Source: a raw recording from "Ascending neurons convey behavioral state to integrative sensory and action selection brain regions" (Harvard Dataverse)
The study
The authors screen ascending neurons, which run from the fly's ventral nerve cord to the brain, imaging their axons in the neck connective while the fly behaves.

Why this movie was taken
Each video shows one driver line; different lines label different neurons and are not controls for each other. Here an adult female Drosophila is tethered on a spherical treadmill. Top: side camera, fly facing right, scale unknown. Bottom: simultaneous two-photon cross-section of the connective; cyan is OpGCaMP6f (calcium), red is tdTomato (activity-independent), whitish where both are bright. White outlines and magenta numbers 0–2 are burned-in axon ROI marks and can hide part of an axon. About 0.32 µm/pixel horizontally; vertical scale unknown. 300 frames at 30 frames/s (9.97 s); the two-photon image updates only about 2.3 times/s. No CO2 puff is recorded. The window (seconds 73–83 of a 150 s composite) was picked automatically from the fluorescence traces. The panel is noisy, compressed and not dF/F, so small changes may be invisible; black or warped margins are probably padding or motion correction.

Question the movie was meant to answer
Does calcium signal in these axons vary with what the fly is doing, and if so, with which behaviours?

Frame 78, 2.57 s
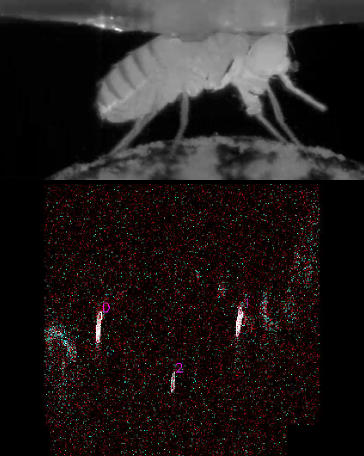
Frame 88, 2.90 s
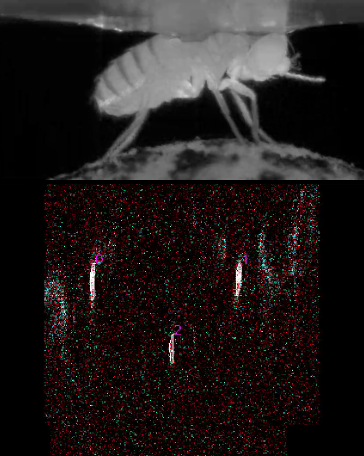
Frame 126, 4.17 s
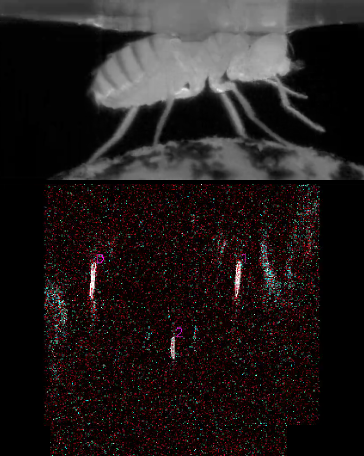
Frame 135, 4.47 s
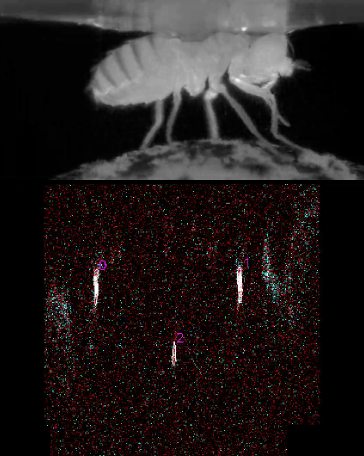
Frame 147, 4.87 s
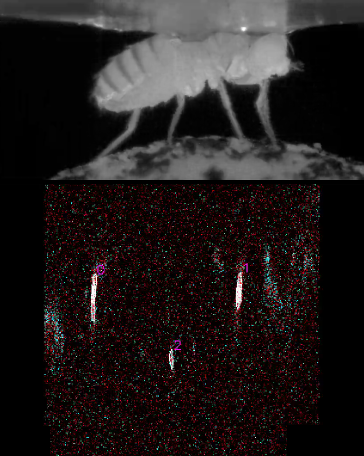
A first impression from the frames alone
Calcium in axons 0 and 1 is already raised in images arriving at step onset, so a preparatory signal is possible. Seen: the images arriving at 2.47 s and 4.23 s already show more mixed GCaMP and tdTomato signal in both axons, within about 0.1 s of the first ball movement. The 7.73 s image, at the start of the turn away, is a weaker third case. Known: an image updated about 2.3 times/s may integrate up to roughly 0.4 s, and GCaMP6f needs time to brighten. Inference: if each image is stamped at the end of its acquisition, some calcium entered before the ball moved. That would suggest weight shift, postural tone or a premotor copy rather than feedback from completed steps. If images are stamped at their start, they cover the movement itself and the argument fails.

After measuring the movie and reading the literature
Early-looking neck-axon calcium is probably image timing
In one fly, the brighter neck-axon images that appear just as it starts to move were probably scanned during the next quarter-second, so they show calcium once movement has begun and are not evidence for a signal that prepares it.

The test that would settle this, raw acquisition times for each image, cannot be run, and there is one fly and one excerpt. Within those limits, the observation holds for two of three events and the preparatory reading does not.

At rest the GCaMP/tdTomato ratio is 0.51-0.58 (axon 0) and 0.45-0.55 (axon 1). The image shown one frame after the ball first moves reads 0.64 and 0.68, and later walking images reach 0.71-0.78. The 4.23 s image steps from 0.63/0.67 to 0.75/0.75. Green rises 17-24% in three of these four axon-events. In the fourth, and at 7.73 s, most of the ratio change is falling red or within noise. At the second event the ball is already moving and the forelegs are in the air.

When were the images taken? The standing fly extends and retracts its proboscis, distorting the neck tissue. All six rest images carry the state the side camera shows just after the image appears, not before. The match is best 6-7 frames after display and has the wrong sign 6 frames before, where end-stamping predicts it. An identical set of images at every lag agrees; adding two later still images weakens the correlation to 0.70-0.81 but not its direction. The Methods align data to the onset of each pulse. Two cruder measures do not help: a moving/still score slightly favours the opposite lag, and a posture regression is nearly flat. I weight the proboscis test because it has sharp on and off times, but it covers few images.

If images are start-stamped, both raised images sampled the axons after the ball moved. The image before the first event sampled a motionless fly at baseline; those before the other two were falling, though the second lies close to its onset. An intermediate value about a quarter-second into walking is what a calcium rise in progress would give.

The excerpt's held, 2.3-per-second display can therefore produce the apparent lead: each image appears to precede what it recorded. A lead shorter than about 0.15 s cannot be excluded. Whether movement-time calcium is feedback or a motor copy is untested.

A movement response is expected. The source paper, the nearest I opened, reports foreleg ascending neurons in SS42740, overlapping with R70H06, active in walking, pushing and grooming. Earlier connective imaging states that it cannot establish whether such signals precede behaviour; whole-brain imaging finds most regions active at or after walk onset and a few earlier. Nothing biologically new is left here.

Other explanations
1. Preparatory signal in end-stamped images (about 5%). For: raised images displayed within 0.03-0.2 s of ball onset, and the moving/still score of a check. Against: proboscis timing, Methods wording, and in image 75 all three axons lie outside their resting heights, although end-stamped it would have scanned them around frame 69, when the fly was motionless.
2. Genuine lead shorter than about 0.15 s (about 6%). Cannot be excluded at 0.43 s sampling; no positive evidence.
3. Proboscis or head movement at frames 71-73 drives the rise. Against as sole cause: both rest images with the proboscis out are not raised (0.58 / 0.45 and 0.55 / 0.55).
4. Motion or focus artefact in the ratio (about 4% as the whole cause). For: red falls in 5 of 6 axon-events. Against: green rises 17-24% in 3 of the 4 axon-events at the two clear onsets, and the ratio stays high through walking.
5. Feedback versus motor copy during movement: untested here.

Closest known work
Nearest: PMC10076225 (opened, source): movement-related activity in SS42740, said to overlap with R70H06; no onset-lead claim in the passages read.
PMC6197219 (opened by passage): connective imaging of moonwalker neurons; says they 'cannot currently establish whether these signals precede these behaviors'. Same limit, other neurons.
PMC10168698 (opened by passage): most brain regions activate at or after walk onset, a few (posterior slope, some dopaminergic components) lead by hundreds of ms; brain regions, not these axons.
PMC9605690 (opened by passage): descending neurons; notes that many ascending neurons encode walking.
Left as new: nothing biological; only the timing check of this one movie.

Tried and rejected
- General motion, head and abdomen position versus axon height: peaks on both sides of zero, the moving/still score slightly favouring negative lags, against my reading.
- Cross-validated posture regression: +7 frames best with 17 images (R2 0.72), but almost flat with 21 images and axon height as target. Not used as proof.
- Correlations at lags -16 to -10 in a check are large but rest on 4 images and have the opposite sign.
- Timing in four other lines: uninformative.
- Calling the 7.73 s event a third case: dropped, green rises only 1-3%.
- Literature search for R70H06: nothing relevant in the hits.

